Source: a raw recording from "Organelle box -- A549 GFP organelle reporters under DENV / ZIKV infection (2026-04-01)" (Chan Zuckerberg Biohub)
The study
Live A549 human lung adenocarcinoma cells, each well carrying one GFP-tagged organelle marker (SEC61B, TOMM20, EEA1 or CLTA), were imaged in 3D on a spinning-disk confocal, in uninfected, Dengue-virus and Zika-virus wells. For EEA1 the record lists 17 Dengue, 17 Zika and 16 uninfected fields, two wells per condition.

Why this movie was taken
It is one of many fields in a systematic collection comparing organelles across conditions; nobody chose it for what it shows. This field is from Dengue well C3. Left: GFP-EEA1, a marker for early endosomes, as the archive's maximum projection (may not span the whole cell depth), gamma 0.7, fixed contrast, brightest parts may saturate. Right: label-free phase, one plane. 0.352 µm per pixel. Four frames, at 0, 6, 12 and 18 h after the first frame; filming began a few hours after virus was added, exact delay and dose not given. No channel reports which cells are infected. Cells can move, divide or detach unseen between frames. No correction for bleaching, drift or focus was added.

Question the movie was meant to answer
Do the number, brightness or distribution of EEA1-positive spots, or the cells' shape and number, change over 18 h in a Dengue-virus well, and does any change differ from uninfected wells?

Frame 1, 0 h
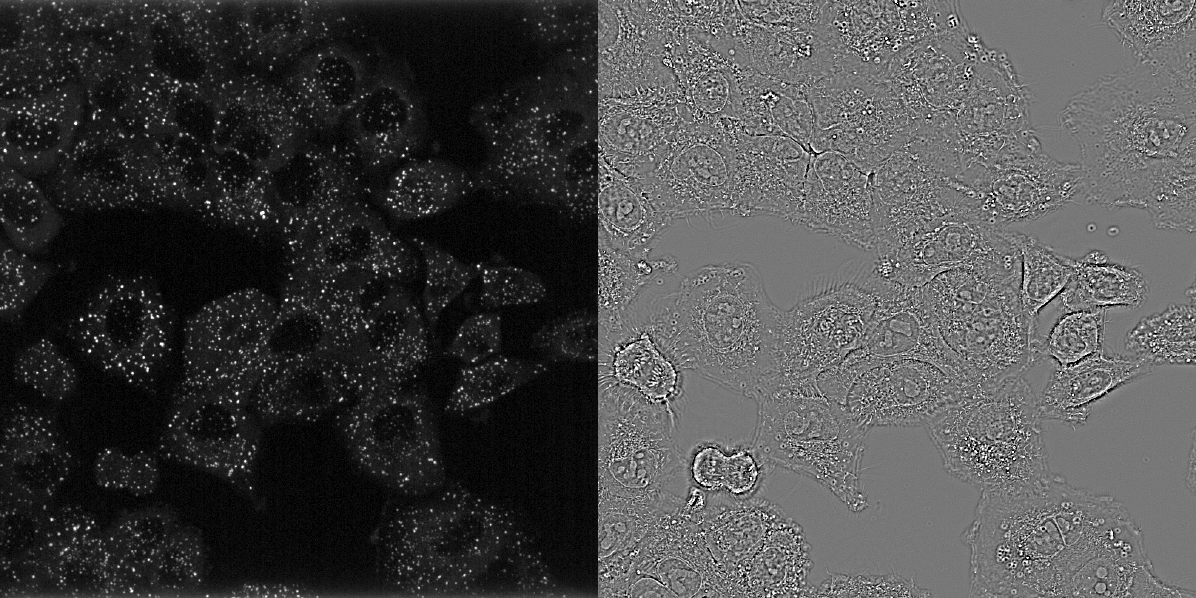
These A549 cells are running ordinary endocytic traffic. Vesicles pinched from the plasma membrane deliver cargo to early endosomes, where EEA1 binds Rab5 and the lipid PI3P and tethers membranes so that they fuse. Each GFP-EEA1 spot is therefore an early endosome or a tight cluster of them, while the faint haze between spots is probably unbound cytosolic EEA1. In other work, dengue virus enters largely by clathrin-mediated endocytosis, passes through early endosomes, and fuses from acidic, usually later, endosomes (PMC2592694) before replicating on ER membranes. Hours after virus addition, the experiment mostly asks whether replication or stress remodels this compartment, beyond the first wave of entry.

At this point the compartment looks dispersed and intact: most cells carry many small, separate endosomes throughout the cytoplasm, around dark nuclei. Cells differ, though. One spread cell at an island's edge has larger, brighter endosomes ringing its nucleus, which could reflect more fusion, higher expression or infection; nothing here separates these. The cells form spread epithelial islands with open gaps, and some smaller, compact cells sit at the margins. The population is clearly cycling: one dumbbell-shaped cell is in cytokinesis, a compact cell near it holds two facing sets of rod-like chromosomes and so is in anaphase, and a flat cell in the central island has a nucleus of coarse threads without nucleoli, probably prophase. Both late-stage dividing cells keep separate endosomes in each half. No general cell loss or rounding is evident.

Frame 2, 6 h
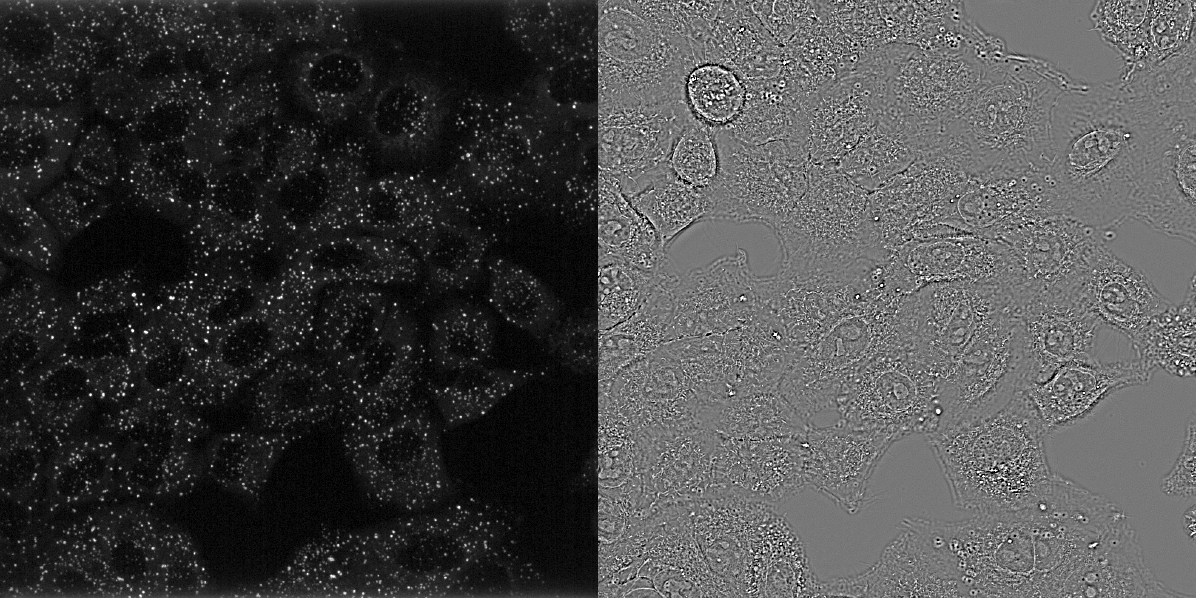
The cells have moved and spread into open space, joining islands into a more continuous sheet. The large gap left of centre has shrunk to about a third of its area, and cells now crowd the area around the place where the edge cell with bright endosomes stood. Actin-driven lamellipodia and new cell-cell contacts probably drive this closure, with some help from division. The cytokinetic pair and the anaphase cell are no longer recognisable; their daughters have probably flattened into the sheet, though six hours is too long to trace them. A newly rounded cell in the upper island has its chromosomes lined up as a bar across its middle, so it is in metaphase rather than losing adhesion. Its EEA1 signal is mostly haze with a few weak endosomes.

Elsewhere the early endosomes remain discrete and dispersed around dark nuclei, so EEA1 is still being recruited to membranes, with no general collapse or clustering. Larger, brighter endosomes persist in the filled region, but whether they belong to the same cell is uncertain. More endosomes there mainly reflect more cells: across the field, the number per area of cell cover has not changed. Active spreading and continued division argue against widespread cytopathic damage so far, but do not rule out infection.

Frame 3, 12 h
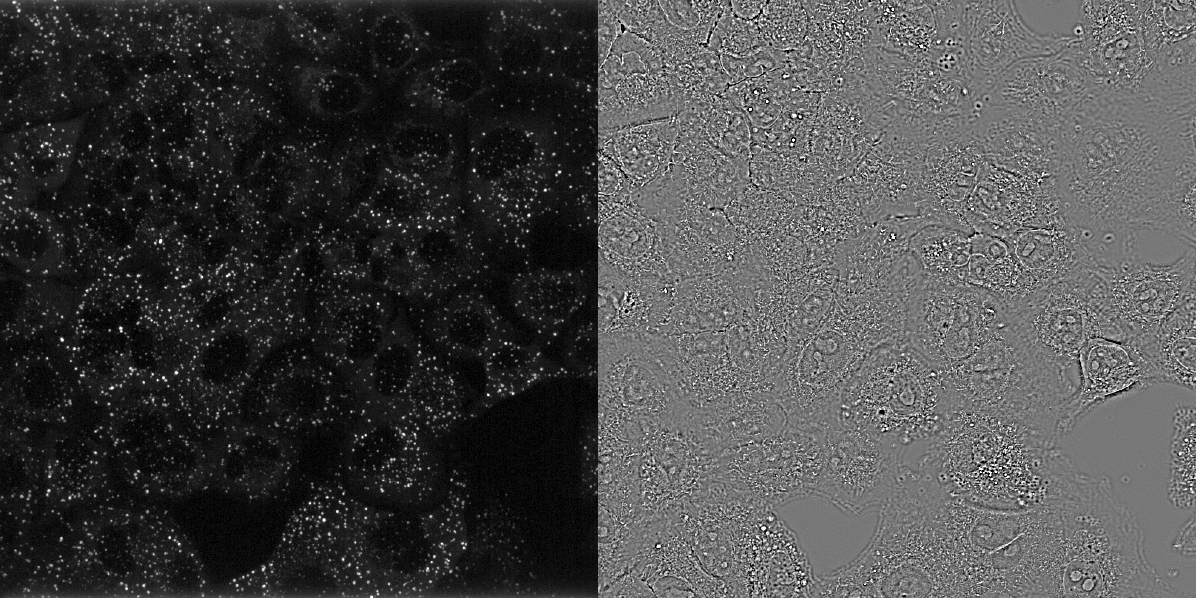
The sheet keeps closing: the opening left of centre is now covered by cells, and the lower gap has shrunk to a notch as its neighbours spread into it, although a wide space remains at the lower right. Cells in the upper left are packed with sharper borders, consistent with crowding and tighter contacts. The metaphase cell there is no longer evident; it has most likely divided and its daughters respread, though neither step was seen.

Early endosomes remain separate and scattered around dark nuclei, so EEA1 recruitment continues without collapse or perinuclear clustering. In the filled region bright endosomes are, if anything, more numerous than at 6 h, probably because more cells now share that area. Cells still differ, with dense, bright endosomes in one near the lower notch and sparse, dim ones in its spread neighbour.

Two lower cells show coarse granules in phase. The one above the lower right space has been granular since 0 h, so its granules are not a new response; the other, nearer the centre, looks coarser than before and has vesicles gathering at its edge. EEA1 does not outline matching large compartments, so these are probably lysosomes, lipid droplets or vacuoles. Stress or infection is possible, but nothing in this movie identifies either.

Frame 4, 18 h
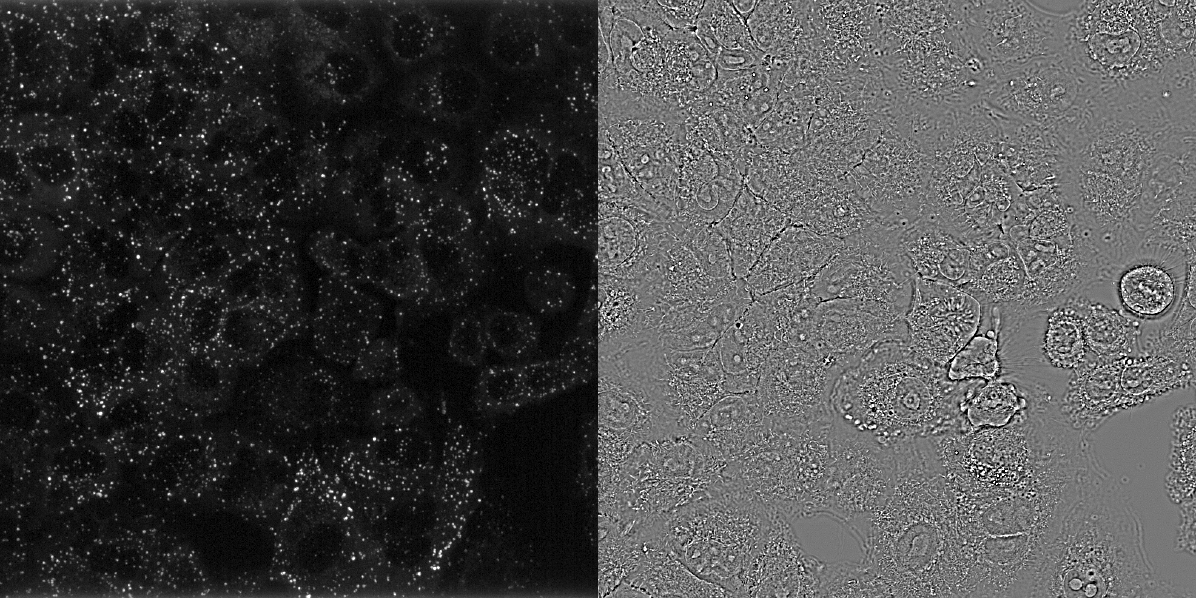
The sheet stops behaving uniformly: it keeps closing on the lower left, where the notch shrinks to a small opening, while several cells to the right of centre pull in. Two neighbours there are now small and high-contrast in phase, one trailing a thin process and the other edged with blebs. Fine lines radiate from the first across the area to its right, which at 12 h held spread cells and scattered endosomes and now has almost none. These are probably retraction fibres left as the cell contracted and gave up adhesion, with thin cell material and small bare patches between them. Mitosis accounts for some of the rounding: the smooth, round cell farther right has a chromosome bar across its middle, so it is in metaphase, and a cell just above the compact pair shows rod-like chromosomes in a radial rosette, probably prometaphase. The compact pair could be recent daughters, dying cells or virus-damaged cells.

Early endosomes remain discrete, but many central cells now carry fewer, dimmer ones, and across the field their number per area of cell cover is about 14% lower than at 12 h. The metaphase cell keeps roughly ten distinct endosomes, grouped on either side of its chromosomes; in other work Rab5 endosomes gather at spindle poles (PMC6163544). The compact cells show haze with fewer, weaker spots, perhaps because they are thicker, or because EEA1 has left membranes. Bleaching or focus may contribute, yet a lower cell keeps a bright crescent of endosomes beside its nucleus, so loss is uneven. Nothing in this movie shows that dengue causes it.

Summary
Early endosomes receive cargo from the plasma membrane, and EEA1, held there by Rab5 and PI3P, tethers them for fusion. At 0 h these A549 cells hold many separate EEA1-positive endosomes around unlabelled nuclei, with clear differences between cells. They form islands with open gaps, and they are cycling: one pair is completing cytokinesis, a neighbour is in anaphase and another cell is probably in prophase. By 6 h the cells have spread and joined, probably through lamellipodia and new contacts with some help from division, and one rounded cell is in metaphase. By 12 h they cover the left-hand gap and have narrowed the lower one, while upper-left cells show tighter borders. At 18 h the sheet is still closing at the lower left, but a few cells right of centre are compact, one with probable retraction fibres spread across an area almost empty of endosomes. A round cell nearby is in metaphase and another is probably in prometaphase, so part of the rounding is division. Many central cells now show dimmer, sparser endosomes, without general clustering or collapse.

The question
The movie answers this partly. Endosomes stay discrete and dispersed in all four frames. Counted per 1,000 µm² of cell cover, bright-enough spots number about 51, 51, 48 and 42 at 0, 6, 12 and 18 h, so the fall comes late; it is strongest in the centre, while a lower cell keeps bright endosomes. The typical brightness of the counted spots hardly changes across the field. Focus, cell thickness, modest dimming or cell exchange could contribute. Cell cover rises from about 78% to 95%, and cell number probably rises too. Cell shape changes from islands to a sheet, with local compaction at 18 h and no widespread loss.

Three uninfected fields from two wells, counted the same way, also close their gaps, and they too contain round or blebbing cells. Their spot density rises by about 11 to 17% over 18 h. It falls by about 18% here and 16% in a second field of this well, but stays level in a field from the other Dengue well. The late fall therefore differs from these uninfected fields but is not shared by both Dengue wells, so it may be a property of this well rather than of infection. The movie cannot say which cells are infected; that needs viral staining and all the matched fields.

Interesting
1. Granular cells lack matching EEA1 compartments. A cell near the centre, recognisable by its place and single large nucleolus, probably persists through all four frames. Its granules coarsen, vesicles line its edge by 18 h, and its endosomes drop to about half between 12 and 18 h. A second granular cell, granular since 0 h, keeps its endosomes, so granules alone do not predict the loss. This could mean lysosomal or lipid-droplet build-up, or early injury. The appearance is clear, the cell's identity probable and the cause unknown. Test with LAMP1 and lipid dyes, plus viral NS3 staining.

2. Endosome brightness differs strongly between neighbours at every time point. It could reflect GFP-EEA1 expression, PI3P levels or infection. I am confident of the variation, not its source. Test by measuring total GFP, a PI3P probe and viral antigen in the same cells.

3. The two metaphase cells, at 6 and 18 h, show only about ten endosomes each, whereas the anaphase cell and the cytokinetic pair at 0 h show nearly thirty. At 18 h the endosomes sit in two groups beside the chromosomes, as expected if they gather at spindle poles (PMC6163544). EEA1 may partly leave membranes in metaphase and return later, but these are different cells, and thickness and focus could mimic this. My confidence is low. Test with minute-scale 3D imaging and a DNA dye.

